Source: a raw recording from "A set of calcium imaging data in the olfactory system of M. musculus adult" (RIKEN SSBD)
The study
A collection of two-photon GCaMP recordings from olfactory sensory neurons and mitral/tufted cell dendrites in living adult mice. Nasal airflow is controlled, and series vary airflow rate, odor, dilution, and periodic versus continuous airflow. Each movie is one trial.

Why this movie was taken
It is one trial with nonanone (1:100, inferred from the file name) in a tracheotomized mouse, with artificial sniffing at one cycle per 0.6 s (inferred). GCaMP3 reports calcium in mitral/tufted cells of the olfactory bulb (dendrites in glomeruli, inferred). Both panels show the same 509 x 509 µm field. Left: gray fluorescence. Right: dF/F against the 48-53 s mean; black no change, red +30%, yellow +80%, white +150% or more, blue -25%, cyan -50%. The 88 frames, 0.429 s apart, cover 39.9-77.3 s of an 81 s recording. Odor onset near 55 s is inferred from other sampled trials, not recorded; offset is not given. A 3-frame running mean and blur smooth the data; motion and bleaching are uncorrected. Sniffs are not resolved, and flicker may be aliasing.

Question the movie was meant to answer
Does calcium signal change across the field during the trial and, if so, where, when and in which direction?

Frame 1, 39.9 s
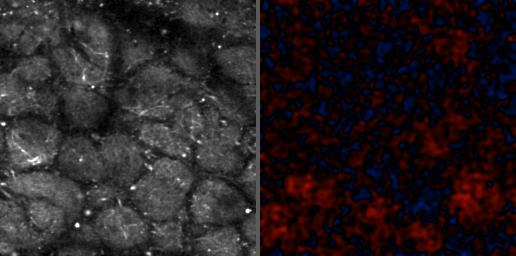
The dorsal olfactory bulb is seen here through its glomeruli, closely packed rounded territories mostly 60-120 µm across, with a few of only 40-50 µm, filled by the apical dendrite tufts of mitral and tufted cells; the bright strands within several are probably thicker dendrites. The darker rims between them fit the juxtaglomerular cells and glia, which lack the sensor, and the broad dark band is probably a blood vessel. In the mouse, sensory neurons expressing one odorant receptor type converge on one or a few glomeruli per map, where they release glutamate onto these tufts. Depolarisation admits calcium, which GCaMP3 reports, while periglomerular and granule cell inhibition can push activity down. Nonanone, a ketone, should therefore recruit only glomeruli whose receptors bind it, and the artificial sniffs deliver it rhythmically.

Odor is presumably not yet present. Most glomeruli lie near their later baseline, but several, nearly all in one half of the field, sit about 5-10% above it. Because these patches have glomerular dimensions, they suggest shared ongoing activity within each tuft. Airflow could drive it: elsewhere, basal glomerular activity falls when a nostril is plugged (PMC13116878). Bleaching or slow drift before the 48-53 s reference could also contribute.

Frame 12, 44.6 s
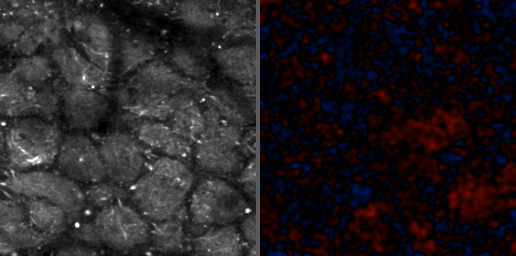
Before odor is expected, individual glomeruli are fluctuating slowly, and not all together. The large glomerulus with a dark, unfilled patch started about 10% above baseline, fell about 6% below it by 41.6 s, and climbed back to about +7% by 43.8-44.6 s. Nearby, a glomerulus crossed by a single bright dendrite also dipped and recovered, but its small neighbour stayed raised while it was low. A cluster of small central glomeruli rose from about 42.5 s to roughly 8%. All these swings stay within about 10% of baseline, while several other glomeruli hold within 2%.

The return of the signal weakens my earlier suggestion of bleaching or steady drift, and opposite signs in adjoining glomeruli make a shared focus shift less likely. Each tuft's mitral and tufted cells probably depolarise together, through common sensory input, gap junctions and glutamate spillover, then relax as periglomerular inhibition and calcium extrusion act. Whether airflow or intrinsic bursting drives this is unclear, and aliased sniff rhythms could distort its timing. Any odor response must stand out above this background.

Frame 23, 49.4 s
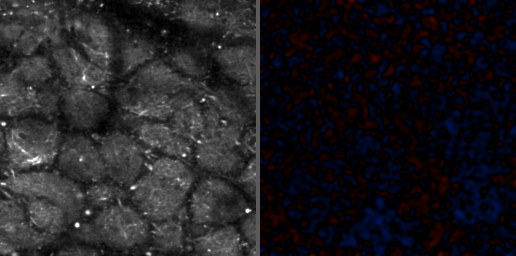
Glomeruli are still rising and falling on their own schedules before odor is expected, and the activity now subsides. The raised central cluster and the dark-patch glomerulus both fell to near baseline by about 45.5 s. The single-strand glomerulus and its small neighbour instead stayed raised, by 6-7% at 46.3 s, then declined. The dark-patch glomerulus rose weakly again near 47.6 s, when an elongated glomerulus elsewhere also brightened, and by 49.4 s both it and the single-strand one sit 2-4% low.

This staggering fits separate tufts briefly admitting calcium, then clearing it as input wanes. A small round glomerulus beside the single-strand one stayed 5-7% below baseline while its neighbour peaked, possibly through interglomerular inhibition, though a coincidental lull is equally plausible. The single-strand tuft stayed raised for over 2 s, longer than the roughly 1.5 s cycle expected from aliased 0.6 s sniffs, which the running mean would also largely flatten, so aliasing alone explains it poorly. From 48 s the reference window itself includes these swings, so the slight dips need not mean active suppression.

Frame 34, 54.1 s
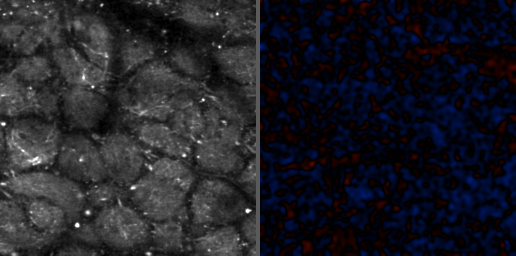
Two glomeruli that had been fluctuating on separate schedules now briefly rise together, still before odor is expected. The dark-patch glomerulus was low at 50.2 s, but by 51.1 s both it and the single-strand one were raised by about 3%. Both were up about 4% at 52.4 s, and by 53.2 s the dark-patch tuft had dropped below baseline and the single-strand one was losing its rise. Their mitral and tufted tufts probably shared some airflow-driven or circuit input, so the asynchrony in my earlier notes is only partial. These swings are only a few percent, and undersampled sniff rhythm could contribute.

By 54.1 s several glomeruli sit weakly below baseline at once, most by only 1-4%, while the small round one beside the single-strand glomerulus is about 7% low. The tissue has not shifted sideways by more than about 0.2 µm, so lateral movement is an unlikely cause; a small focus change, a lull in input or broad inhibition remains possible. No glomerulus yet shows a response that can be attributed to nonanone.

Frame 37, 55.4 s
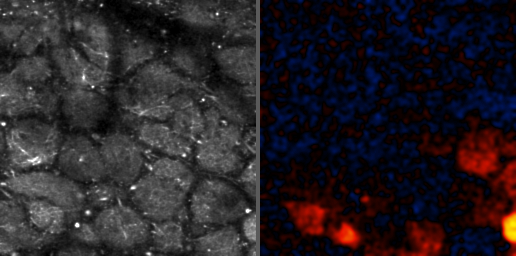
Nonanone has probably now reached the olfactory epithelium, and a selected set of glomeruli responds almost together. None stood out through 54.9 s, yet by 55.4 s a glomerulus at the field edge is up about 75%, enough to brighten in raw fluorescence, while a small one is up about 40% and several others, including the large one that borders the central group, by 10-20%. Sensory axons in these glomeruli probably release glutamate that depolarises mitral and tufted tufts, opening NMDA receptors and voltage-gated calcium channels. The running mean blurs exact onset and understates the first rise.

The signal fills whole glomeruli and stops near their borders: the neighbour of the strongest responder stays slightly low. This fits receptor-specific input and argues against movement. Responders so far lie in one half of the field; elsewhere, glomeruli tuned to chemically related odorants cluster locally (PMC9352350), though ketones were not singled out there. Of the restless glomeruli, the single-strand one's small neighbour is among the early responders at about 10%, while the dark-patch and single-strand ones have barely moved. Weak dips elsewhere predate the response and cannot be assigned to odor-evoked inhibition.

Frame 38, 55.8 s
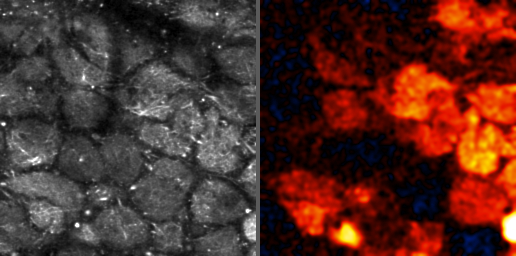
Nonanone's response has spread within one frame from a few early glomeruli to much of the field. The early responders climb steeply: the edge glomerulus reaches the display ceiling of at least 150%, the small one is near 100%, and the large one goes from about 15% to roughly 60%. Large central and vessel-side glomeruli that were flat or slightly low now rise by about 40-55% and brighten in raw fluorescence, so their tufts lagged by roughly one frame. Receptors with higher affinity probably drive the first group, with weaker ones recruited as odor builds over a sniff or two; the running mean prevents finer timing.

Recruitment now crosses both halves of the field. The restless dark-patch glomerulus joins at about 25%, the single-strand one lifts weakly, and a glomerulus near the vessel, divided by a dark slit, begins to rise on one side of it. Several glomeruli, including the strongest responder's neighbour, stay flat or slightly low. These sharp borders argue against a focus shift, and silent neighbours may lack sensitive receptors or be inhibited.

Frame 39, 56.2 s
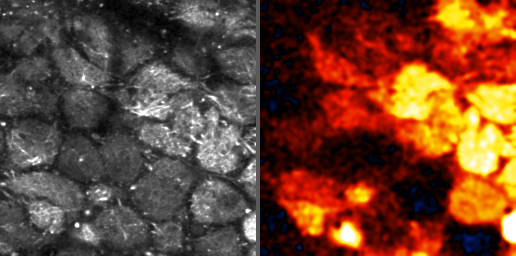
Nonanone's response now grows mainly in strength, with some weaker glomeruli still joining. The large central tuft and those beside the vessel climb from about 40-55% to roughly 80-125%, while the large early responder reaches about 115%. The small early one reaches the display ceiling at its core, and its small round neighbour more than doubles to about 70%, having sat below baseline just before the odor. Continued sensory glutamate release, amplified by external tufted cells and dendritic glutamate spillover, is probably loading these tufts with calcium faster than they clear it. GCaMP3 kinetics and the running mean also stretch the rise.

Gains differ: the elongated glomerulus stays near 25%, and the dark-patch one beside the strongest responder reaches only about 55%, suggesting weaker receptor drive or stronger periglomerular inhibition. The slit-divided tuft doubles to about 30% on one side of its slit, and a second vessel-side glomerulus rises from under 10% to nearly 30%. A many-stranded glomerulus on the opposite side of the field lifts to about 9%, small but well outside its very steady baseline. The dim central pair and the strongest responder's dark neighbour remain at baseline, so the map stays selective.

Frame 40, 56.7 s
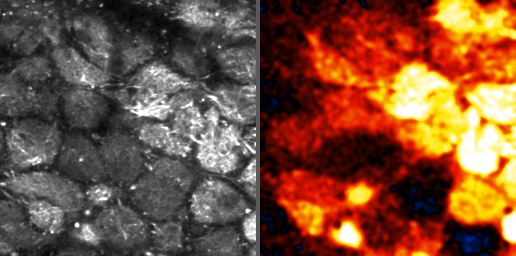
Calcium is still building in the responding tufts, and weaker ones continue to be drawn in. The large central glomerulus and the large early responder climb to about 130-150%, and the vessel-side ones reach about 90-140%. In contrast, the elongated glomerulus holds near 25% and a small round one next to it near 60%, so some tufts are already levelling off, probably from limited receptor drive or periglomerular inhibition. The small early responder's neighbour is still climbing, to about 95%, and the dark-patch glomerulus reaches about 70%.

The slit-divided glomerulus rises to about 50% on one side of its slit but only to about 25% on the other, so it may be two glomeruli with different inputs. The many-stranded one reaches about 16%; it had varied by no more than 2% before odor, so this late, slow rise is very probably a response.

The dim central pair stays within about 6% of baseline, and the strongest responder's dark neighbour remains flat. These insensitive tufts therefore show no clear new odor-evoked suppression.

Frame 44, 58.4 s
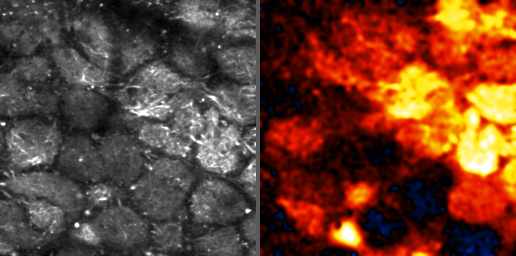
Mitral and tufted tufts are now diverging: most responders relax, but at very different rates. The strongest early responder, at the field edge, collapses from near the display ceiling at 57.1 s to about 20%, and its moderate neighbour, the dark-patch glomerulus, halves from about 60-70% to 30%. The elongated glomerulus and the one above the dim central pair lose most of their rise by 57.1-57.5 s. The large central and vessel-side tufts slip only to about 85-120%, while the small early responder still reaches the ceiling. The many-stranded tuft instead climbs slightly, to just over 20%, and a weaker vessel-side tuft does not peak, near 60%, until 57.1 s.

Because the decays are staggered and one tuft still rises, simple odor removal explains this poorly, though offset time is unknown. Sensory-neuron adaptation, GABA-mediated suppression of axonal release and periglomerular inhibition probably curb tufts unequally. Initial strength evidently does not predict persistence.

The single-strand glomerulus, beside the small early responder, drops from about 12% above baseline at 56.7 s to weakly below it, possibly through lateral inhibition or ebbing spontaneous input.

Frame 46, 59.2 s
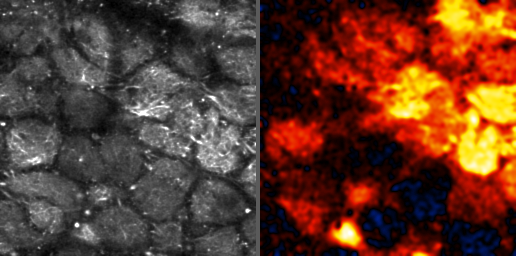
Nonanone's map is now narrowing: tufts that had already weakened keep fading, while the strong ones decline only slowly. The edge glomerulus finishes its collapse, reaching baseline by 59.2 s, and the moderate dark-patch responder falls from about 30% to 15%, most of it by 58.8 s. The large early responder next to it slips from about 120% to just under 100%, and the small early one's ceiling-level core shrinks. The central tuft eases by roughly 10-15 percentage points, and the vessel-side ones nearly hold.

GCaMP3 signals generally decay within about a second of calcium falling, so these plateaus, over 2 s old, probably need continuing calcium entry from repeated sniffs. Where drive is weaker, sensory adaptation and periglomerular inhibition may outweigh it, though slower calcium clearance in strong tufts could contribute.

The many-stranded tuft reaches its maximum, near 24%, outlasting the moderate responder, which supports late recruitment. The single-strand glomerulus stays about 3% low without clearly deepening, leaving lateral inhibition unproven.

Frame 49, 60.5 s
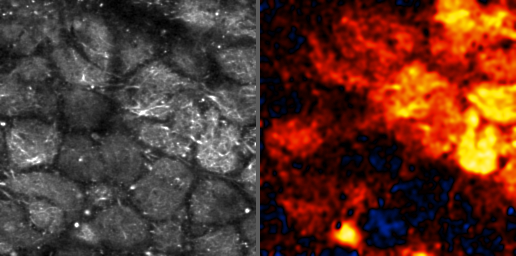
Nonanone's map keeps narrowing as weaker tufts finish clearing calcium and the central tuft loses ground. The moderate dark-patch responder fades from about 15% to 5%, and the small early responder's round neighbour falls from about 40% to 23%. The large central tuft slips from about 70-105% to 55-70%, and the small early responder from about 130% to just over 100%, while the large early responder eases only to about 90%. Neighbouring tufts thus decay at different rates, which fits drive adapting or being inhibited glomerulus by glomerulus, probably with sniff-locked input still sustaining the strongest.

The many-stranded tuft stays just over 20%, an odd-one-out that rose slowly and is now among the steadiest, so a genuine late odor response is likely.

The single-strand glomerulus beside the small early responder becomes more uniformly low, but by only about 6%, close to its pre-odor dips. The larger silent one nearby stays within 2% of baseline. Its shape fits local inhibition better than a field-wide shift, though ebbing spontaneous input remains possible.

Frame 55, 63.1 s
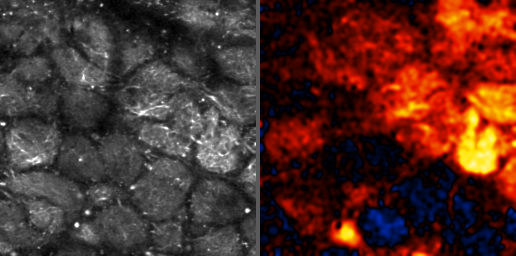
Nonanone's map is now losing strength even in tufts that had held a plateau, while a weak dip beside it becomes clearer. The vessel-side glomeruli slide from about 65-75% to 45-60% and the central tuft from about 55-70% to 40-60%, yet the large early responder stays near 90%. This spread still fits glomerulus-specific adaptation or inhibition, with continuing drive keeping calcium high in the most persistent tuft. The many-stranded tuft holds near 20% until about 62.3 s, then eases to 15%.

The single-strand glomerulus shallows slightly around 61.4-61.8 s, then becomes almost uniformly low by 63.1 s, about 9% below baseline and roughly twice as deep as its pre-odor dips. Short-axon and periglomerular cells could be hyperpolarising these tufts or cutting their sensory input; in other work, suppression in some mitral and tufted cell glomeruli grows as excitation elsewhere rises (PMC11908152). Here excitation is already waning, so ebbing ongoing input is as likely. The dim central pair and the large silent glomerulus stay within 1-2% of baseline, which argues against a broad drift. The edge glomerulus, the strongest at first, has also slipped about 7% below baseline.

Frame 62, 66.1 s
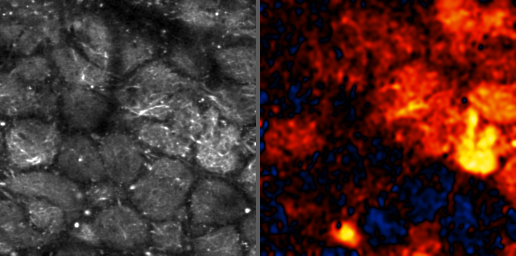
Nonanone-driven activity keeps ebbing at different rates in different tufts, but it has not ended. The vessel-side glomeruli slip from about 45-60% to 40-50%, the slit-divided glomerulus fades to about 15% on both sides, and the central tuft eases only slightly. The large early responder still holds near 80-85%. A GCaMP3 signal this long-lived probably still needs sniff-driven input, though slow calcium clearance could help. Within the central tuft, bright strands, probably thick mitral or tufted dendrites, stay above the surrounding fine branches. The many-stranded glomerulus no longer declines, holding near 16%.

The low single-strand glomerulus is at its deepest, about -9%, around 63.5 s, then recovers partly to about -5%, while the dim central pair and the large silent glomerulus stay within 3% of baseline. Local inhibition may be easing as its drivers weaken, but this waxing and waning also resembles ongoing fluctuation. Its small neighbour, which responded early and had fallen back to about 3%, rises again after 64.0 s to 10-13%, slightly beyond its pre-odor range.

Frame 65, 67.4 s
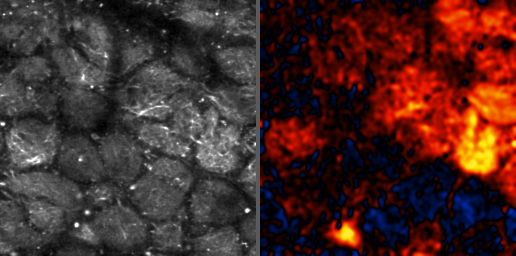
Nonanone-driven activity declines only slowly now, while the moderate dark-patch responder, already back at baseline, begins to sink below it. The large early responder eases from about 80% to 70%, and the tuft adjoining it holds near 45-50%. Continuing sniff-driven input probably still offsets much of the calcium extrusion, with sensory adaptation slowly gaining. The slit-divided glomerulus fades to about 12-13%, and the many-stranded one holds near 17%.

The dark-patch tuft goes from about -2% to -6%, mostly by 66.6 s, so a glomerulus that was excited by nonanone now reads low. The large silent glomerulus beside it is only about 3% low, the dim central pair stays at baseline, and the single-strand tuft deepens briefly and then shallows. Short-axon and periglomerular inhibition could be responsible for the dark-patch dip, but it is no deeper than that tuft's pre-odor swings, so ebbing spontaneous input fits too. One weak vessel-side glomerulus meanwhile rises from about 19% to 25% as its neighbours fade, suggesting that its drive is partly separate.

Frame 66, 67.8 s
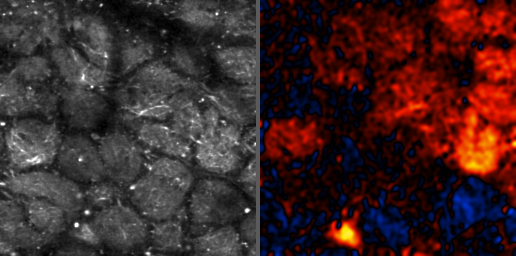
Mitral and tufted tufts that had been fading slowly and separately now lose calcium together, in one frame, which suggests their shared nonanone drive has been withdrawn. The large early responder falls from about 70% to 50%, the tuft adjoining it from about 45% to 27%, and the central tuft from about 30-50% to 20-30%, its thick dendrites staying brightest. Most vessel-side tufts weaken too. These losses are two to four times the shared frame-to-frame ripple of the preceding 2 s. Earlier staggered decays fit adaptation or local inhibition, whereas this synchrony fits odor offset, with extrusion now outpacing calcium entry. The offset time is unrecorded, and the running mean probably softens the drop.

The small early responder stays near 80-90%, the many-stranded tuft near 14%, and the weak vessel-side tuft edges up to nearly 30%, arguing against a field-wide dimming and perhaps reflecting slower clearance or separate input. Of the two low tufts bordering the large early responder, the silent one returns just above baseline while the former moderate responder deepens to about -9%, so their dips do not simply follow its activity.

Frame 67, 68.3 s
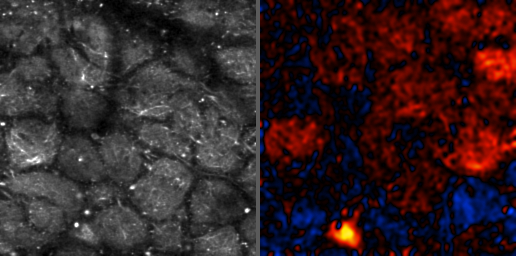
Calcium keeps draining from most nonanone-responsive tufts, a second consecutive fall that strengthens the case for odor withdrawal over a sniff trough. The large early responder drops from about 50% to 20%, the tuft adjoining it from about 27% to 9%, and the central tuft to about 10-20%, with its thick dendrites still slightly higher. Once sensory glutamate release stops, pumps and exchangers would clear calcium within about this time, though GCaMP3 unbinding and the running mean stretch the fall.

Clearance is not uniform: one vessel-side tuft holds near 30% while others there fade to about 15%, and the small early responder stays near 80-90%. Lingering odor on sensitive receptors, or firing that outlasts the odor, could sustain these. The many-stranded tuft eases to about 12%. Others overshoot in the opposite direction: the small round glomerulus beside the elongated one and a responder at the field edge both cross from just above baseline to 7-9% below it.

The low former moderate responder stays at about -10% although the large early responder beside it has more than halved, so any inhibition from it must outlast its activity, or the dip has another cause. The silent glomerulus on its other side and one of the dim central pair instead rise by about 6%.

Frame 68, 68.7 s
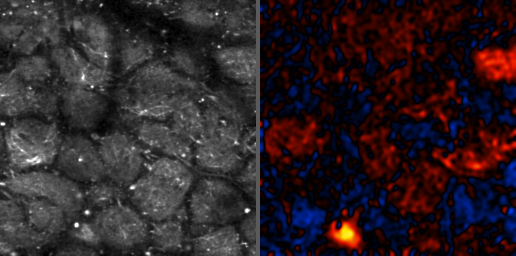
Most responsive tufts have now nearly finished clearing their nonanone-evoked calcium, a third consecutive fall that fits odor withdrawal better than a sniff trough; the three-frame mean alone would spread one abrupt loss over about this long. The large early responder drops from about 20% to a patchy 11%, and the central tuft's fine branches reach baseline. Thin strands, probably thick dendrites, still stand out in both. The tissue has drifted sideways by only about 1.2 µm and the strands remain when that is allowed for, so slower clearance in larger-volume processes is the better explanation. Most vessel-side tufts fade to within 5% of baseline.

The exceptions persist: one vessel-side tuft near 27%, the small early responder near 75-90% and the many-stranded tuft near 9%. Their receptor input or calcium clearance does not seem to follow the common time course.

A glomerulus below the central tuft and two other former responders now lie 5-13% below baseline, possibly because inhibition outlasts excitation or because adapted sensory axons fire less than before. In contrast, the large silent glomerulus and one of the dim pair, never clearly excited by the odor, peak about 8% above baseline as the others fall. This small, glomerulus-shaped rise could be release from lateral inhibition, a weak off-response, or coincidence.

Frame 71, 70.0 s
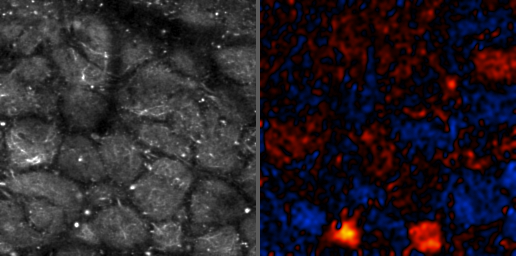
Most nonanone-responsive tufts have finished their calcium clearance, but the small neighbour of the single-strand glomerulus is reactivated after the presumed odor withdrawal. It lay within 5% of baseline through 68.7 s, rises to about 13% by 69.1 s and about 25% by 70.0 s, up to 35% in its brightest parts, and its dendrites brighten in raw fluorescence. The rise fills its territory and stops at its border, so its tufts probably share a fresh depolarisation. This same glomerulus fluctuated before the odor, rose to about 20% at odor onset and stirred again near 65 s. Rebound after inhibition lifts or late receptor input could cause the new rise, but a spontaneous burst is equally plausible in one trial.

The large early responder shrinks to a few raised strands and its adjoining tuft sinks to about -7%. The persistent vessel-side tuft slips from about 27% to 15% and the many-stranded one to about 7%. The small early responder loses about a fifth of its signal, to 60-70%, but its calcium still outlasts the others.

The glomerulus below the central tuft, the former moderate responder and several other former responders lie 7-14% low. Lingering inhibition or reduced ongoing input could explain this. The brief rise in the large silent glomerulus is already over.

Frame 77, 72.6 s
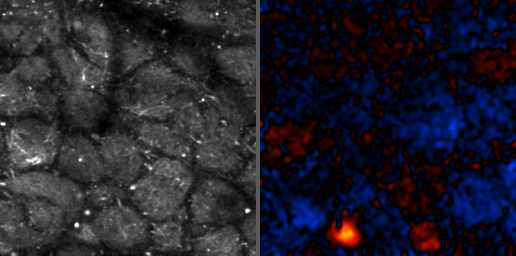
Most responsive tufts have cleared their nonanone-evoked calcium, and a subset now settles below baseline. The edge glomerulus, the small round one beside the elongated glomerulus, the former moderate responder and the cluster below the central tuft sit roughly 7-15% low, while the central tuft itself has lost its raised thick dendrites and lies only about 2% low. The silent glomeruli, the dim pair and the slit-divided tuft stay within about 3-5% of baseline, so bleaching or field-wide drift explains this poorly. The low tufts include many that fluctuated most before the odor, so lost ongoing input, perhaps from adapted sensory axons, is a natural explanation; lingering periglomerular inhibition or afterhyperpolarisation is another. In other work, prolonged odor reduces later glomerular responses mainly through adaptation in the periphery (PMC4585128).

The persistent vessel-side tuft first climbs from about 15% back to 23% at 70.9 s, then drops to about 5% by 72.6 s. This rebound makes slow clearance alone an unlikely explanation and favours renewed depolarisation, either spontaneous or from late input. The reactivated small glomerulus fades from about 25% to 10%, a transient of a few seconds. The small early responder falls to about 45-50% by 71.7 s, then regains about 10 points, which suggests continuing calcium entry.

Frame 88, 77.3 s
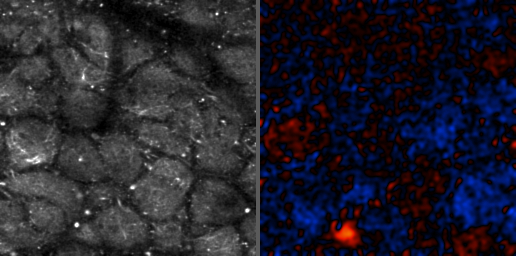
Most mitral and tufted tufts are back near baseline, yet a few remain active and others remain low as the movie ends. The small early responder falls from about 55-60% to 40-45% by 74.3 s, then declines little. It stays raised almost 10 s after the presumed odor withdrawal, far longer than GCaMP3 decay, so calcium entry probably continues, from odor lingering on sensitive receptors or from persistent firing.

The reactivated small glomerulus recovers to about 17% near 74 s before fading to baseline by 77.3 s, so its activity lasted longer and less smoothly than the brief transient I described. A vessel-side tuft peaks weakly, near 8%, around 75.2 s, resembling the staggered pre-odor fluctuations.

Several former responders, including the edge glomerulus and the small round one beside the elongated glomerulus, hold 10-14% below baseline to the end without recovering, while silent glomeruli stay near baseline. The former moderate responder shallows to about -6% at 76.4 s and deepens to -11% by 77.3 s. Such waxing argues against bleaching, and the long, selective shortfall fits reduced ongoing input as well as lingering inhibition.

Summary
Each glomerulus collects sensory axons expressing one receptor type. Their glutamate depolarises mitral and tufted tufts, admitting the calcium GCaMP3 reports, while local interneurons can restrain it. Before 55 s, several glomeruli fluctuated by up to about 10%, partly independently, while others were steady. At 55.4 s a few rose sharply. By 55.8 s recruitment crossed the field, and by 56.7 s several tufts neared or exceeded 150%.

Time courses then diverged. The edge glomerulus collapsed by 58.8 s, others faded over seconds, and the large early responder held at about 80-95% from 59 to 66 s. The many-stranded tuft rose late, to about 24%. Adaptation and inhibition probably shaped these differences.

From 67.8 to 68.7 s most remaining responders fell together, probably at odor withdrawal. A subset then settled 7-15% below baseline and stayed there, while two glomeruli not clearly excited by the odor briefly rose by about 8%. The small early responder was still raised at 77.3 s.

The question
Yes for excitation: the movie clearly shows where and when calcium rises. Frames at 55.4-56.7 s show a selective, glomerulus-bounded increase in the central, vessel-side, large early, small early and edge glomeruli. Frames at 57.1-67.4 s show unequal decay, and those at 67.8-68.7 s a shared fall.

Decreases are smaller and answered only partly. During the presumed odor, the single-strand tuft beside the small early responder falls about 9% below baseline (63.1-63.5 s), within reach of ongoing fluctuation. After the shared fall, former responders such as the edge, small round and dark-patch glomeruli stay about 6-14% low while silent glomeruli stay near baseline, so bleaching or drift alone is unlikely, but the mechanism is open.

Attribution to nonanone is likely, not proven, because odor timing is unrecorded and this is one trial.

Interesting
1. Several excited glomeruli reverse sign: the edge, small round and dark-patch responders end about 10% below their pre-odor level. Among 13 strong responders, the shortfall tends to be deepest in those that fluctuated most before odor, which suggests loss of ongoing sensory input through adaptation; lingering inhibition is the rival. The reversal is fairly certain, its cause is not, and the correlation comes from one trial with regions of unequal size. Imaging sensory axons alongside tufts, with blank trials and local GABA receptor block, would separate them.

2. Initial strength does not predict persistence: the edge glomerulus collapses within seconds, while the small early responder outlasts the presumed odor by almost 10 s. This could reflect receptor adaptation, odor retention or persistent tuft firing. The difference is clear, the mechanism open. Simultaneous imaging of sensory axons and tufts, with measured odor clearance, would separate these.

3. A small glomerulus that fluctuated before odor and responded by about 20% at onset is reactivated at 69.1-70.0 s, after the presumed withdrawal, reaching about 25%. It could be an off-response, rebound or a spontaneous burst; my confidence in an odor link is low. Varying odor duration would show whether the rise follows offset, and faster imaging would exclude sniff aliasing.

